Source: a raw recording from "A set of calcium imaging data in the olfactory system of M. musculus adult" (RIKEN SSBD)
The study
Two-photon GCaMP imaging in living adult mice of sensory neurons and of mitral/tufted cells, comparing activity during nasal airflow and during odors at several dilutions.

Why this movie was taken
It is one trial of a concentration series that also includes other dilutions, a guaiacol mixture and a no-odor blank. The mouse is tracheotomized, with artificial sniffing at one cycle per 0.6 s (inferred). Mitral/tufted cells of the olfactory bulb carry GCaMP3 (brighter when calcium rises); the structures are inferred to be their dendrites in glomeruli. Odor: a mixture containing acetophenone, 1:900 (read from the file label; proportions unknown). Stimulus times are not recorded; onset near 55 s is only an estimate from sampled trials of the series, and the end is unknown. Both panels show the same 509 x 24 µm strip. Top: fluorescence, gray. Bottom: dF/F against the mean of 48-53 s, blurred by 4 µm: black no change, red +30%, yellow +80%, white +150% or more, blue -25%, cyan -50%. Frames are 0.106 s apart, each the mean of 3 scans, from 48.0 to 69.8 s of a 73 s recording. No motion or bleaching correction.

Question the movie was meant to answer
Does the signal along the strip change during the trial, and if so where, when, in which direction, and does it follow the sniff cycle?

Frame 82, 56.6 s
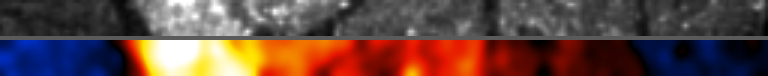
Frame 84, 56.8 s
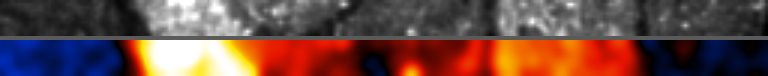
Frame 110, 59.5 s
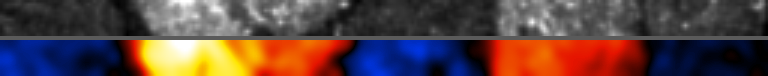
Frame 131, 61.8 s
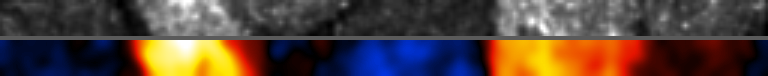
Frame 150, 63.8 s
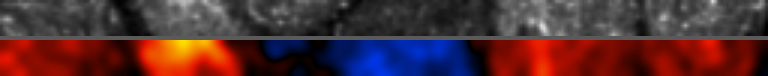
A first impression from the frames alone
A strongly excited glomerulus turns into a flat, long depression, loses its sniff rhythm, and regains the rhythm before the level. Seen: mitral/tufted calcium peaks near +130% at 55.7 s, crosses its mean near 57.3 s, and stays about 10-16% low until 68.0 s with almost no 0.6 s cycle. Small lifts one sniff apart then return and grow (68.0, 68.6, 69.2-69.3, 69.8 s). It is depressed while adjoining glomeruli stay strongly active, and remains so for over six seconds after the probable odor end near 61.3 s. Earlier notes report the depression in the other odor trials and not in the blank. Inference: loss of both level and rhythm suggests that the airflow drive itself is blocked, for example by sensory axon adaptation or depolarization block, presynaptic GABA-B inhibition, or strong postsynaptic inhibition. Ordinary decay of a response would return it to a cycling rest. Sniff-by-sniff recovery suggests a slow variable wearing off.

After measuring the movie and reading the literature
One odor-excited glomerulus goes silent for seconds
In one mouse, one cluster of nerve-cell branches in the smell center (a glomerulus) responded strongly to odor in all four odor trials examined, then fell below its resting brightness and stopped following the artificial sniffs until 4 to 7 seconds after the odor probably ended, while an equally excited neighbor did not.

The tests that would show cause (sensory-terminal imaging, inhibitory blockers, varied odor duration) cannot be run here, and one test came out against a simple cause: equally strong excitation does not silence the neighbor G2 in any of 4 odor trials.

What is seen is firm. Mitral/tufted dendrites in this strip follow each 0.6 s artificial sniff even without odor. G4 rises to +121% on the color scale at 55.7 s, crosses its mean near 57.5 s and sinks about 15% below it. Its sniff rhythm falls from 0.125 to 0.012 during odor and 0.006 after, the latter at noise, while the other five regions cycle. A tenth of the normal rhythm would have shown. It happens in 4 of 4 odor trials, lasting 6.1, 5.2, 4.1 and 3.6 s past 62 s, and in 0 of 1 blank. Drift, repeated frames, saturation and scan averaging do not explain it.

Rhythm and level return together, rhythm slightly ahead; the claim that rhythm returns before level is weak. During the fall, rhythm is lost first.

What withholds the airflow drive is inferred. G1, not excited in odor, is depressed during odor in 4 of 4 trials but cycles again from about 62 s, so the late silence is not field-wide. In one trial (1:2700) G4 follows sniffs late in odor and stops when odor ends, 0.093 to 0.002: odor could drive it, airflow could not. An adapted sensory input with raised threshold fits this and is my best guess at 45%, with slow inhibition inside the glomerulus close behind.

Evidence against: G2, as strongly excited, is never silenced; without G4, peak and silence are unrelated (rho 0.15). The strongest acetophenone recovers before the weaker ones, though trial order is unknown. Recovery time broadly follows lingering activity in neighbors (n=4), as lateral inhibition would predict. In 1:100 the rhythm returns about 160 degrees out of its old phase, so it may not be the original airflow rhythm; the other three return within about 10 degrees. The blank contains small stimulus-timed responses.

The nearest paper opened, PMC8059884, ties mitral/tufted suppression to reduced glutamate drive. Left as new is the lasting loss and return of the airflow rhythm in one glomerulus of one mouse. The probable source paper could not be read and its traces may show it. This is a repeatable, glomerulus-specific case of a known kind of suppression, with its mechanism open.

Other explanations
Slow inhibition within G4 (presynaptic GABA-B or GABA-A), about 30%: fits specificity to one glomerulus; the long duration is a difficulty. Not separable from sensory adaptation here.
Lateral inhibition of G4 by neighbors still active after odor, about 20%: the summed G2+G5+G6 level at 62.4-66 s (1.71, 1.07, 0.27, 0.59 for 1:900, 1:2700, 1:100, Gua) broadly follows recovery time (68.8, 67.9, 66.4, 66.4 s), n=4. Against: in guaiacol G2 is at +0.02 while G4 is deepest, and G1 beside active G2 is free. Selective wiring to G4 is not excluded.
Depolarization block, about 3%: may act during odor; the late 1:2700 response and seconds of silence after odor argue against it.
Artefact as the whole cause, about 2%: see tried_and_rejected. Nonlinearity of GCaMP3 at low calcium may hide a small rhythm and help rhythm and level vanish together.

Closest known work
Nearest: PMC8059884 (opened in passages). Same: mitral/tufted calcium suppression nearly always goes with glutamate drive below baseline, with sensory adaptation among the proposed causes. Differs, and left as new: seconds-long loss of the airflow rhythm after excitation in one glomerulus, and its return.
PMC8474650 (opened in passages): output adapts more than input; rare suppressed and off types; supports a bulb contribution, against a purely sensory cause. PMC4585128 (opened in passages): habituation after 30 s odor mainly peripheral, lasting minutes. PMC6597857 (opened in passages): inhalation-linked suppression. PMC13116878 (opened in passages): resting activity partly driven by airflow. PMC11908152 (opened in passages): excitation and suppression across concentrations. PMC7335155 (not opened): receptor antagonism, relevant to G1.

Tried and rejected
Artefacts: shift at most 0.4 enlarged pixel, no repeated frames and under 0.1% saturated pixels; silence reversible and local, so not bleaching. Averaging 3 scans (0.106 s) keeps 95% of a 0.6 s rhythm, and G4 cycles normally in the same files before odor, so averaging, blur or excerpting cannot make the silence; the excerpt does cut off the end of recovery in the main trial (69.8 s). G4 column 472-488 is a mixed border.
Claims dropped: strong excitation alone causes silence (G2 contradicts); duration grows with concentration (contradicted); rhythm clearly precedes level (weak).
Analysis corrections: an initial 1.623 Hz frequency made phase drift; replaced by 1.6685 Hz. Brightness not compared between movies: blank gray baseline is about 1.8x the acetophenone trials', presumably display scaling.
Not possible here: sensory-terminal or glutamate imaging, GABA blockers, odor-duration change, exact repeats of one dilution, other mice, trial order.

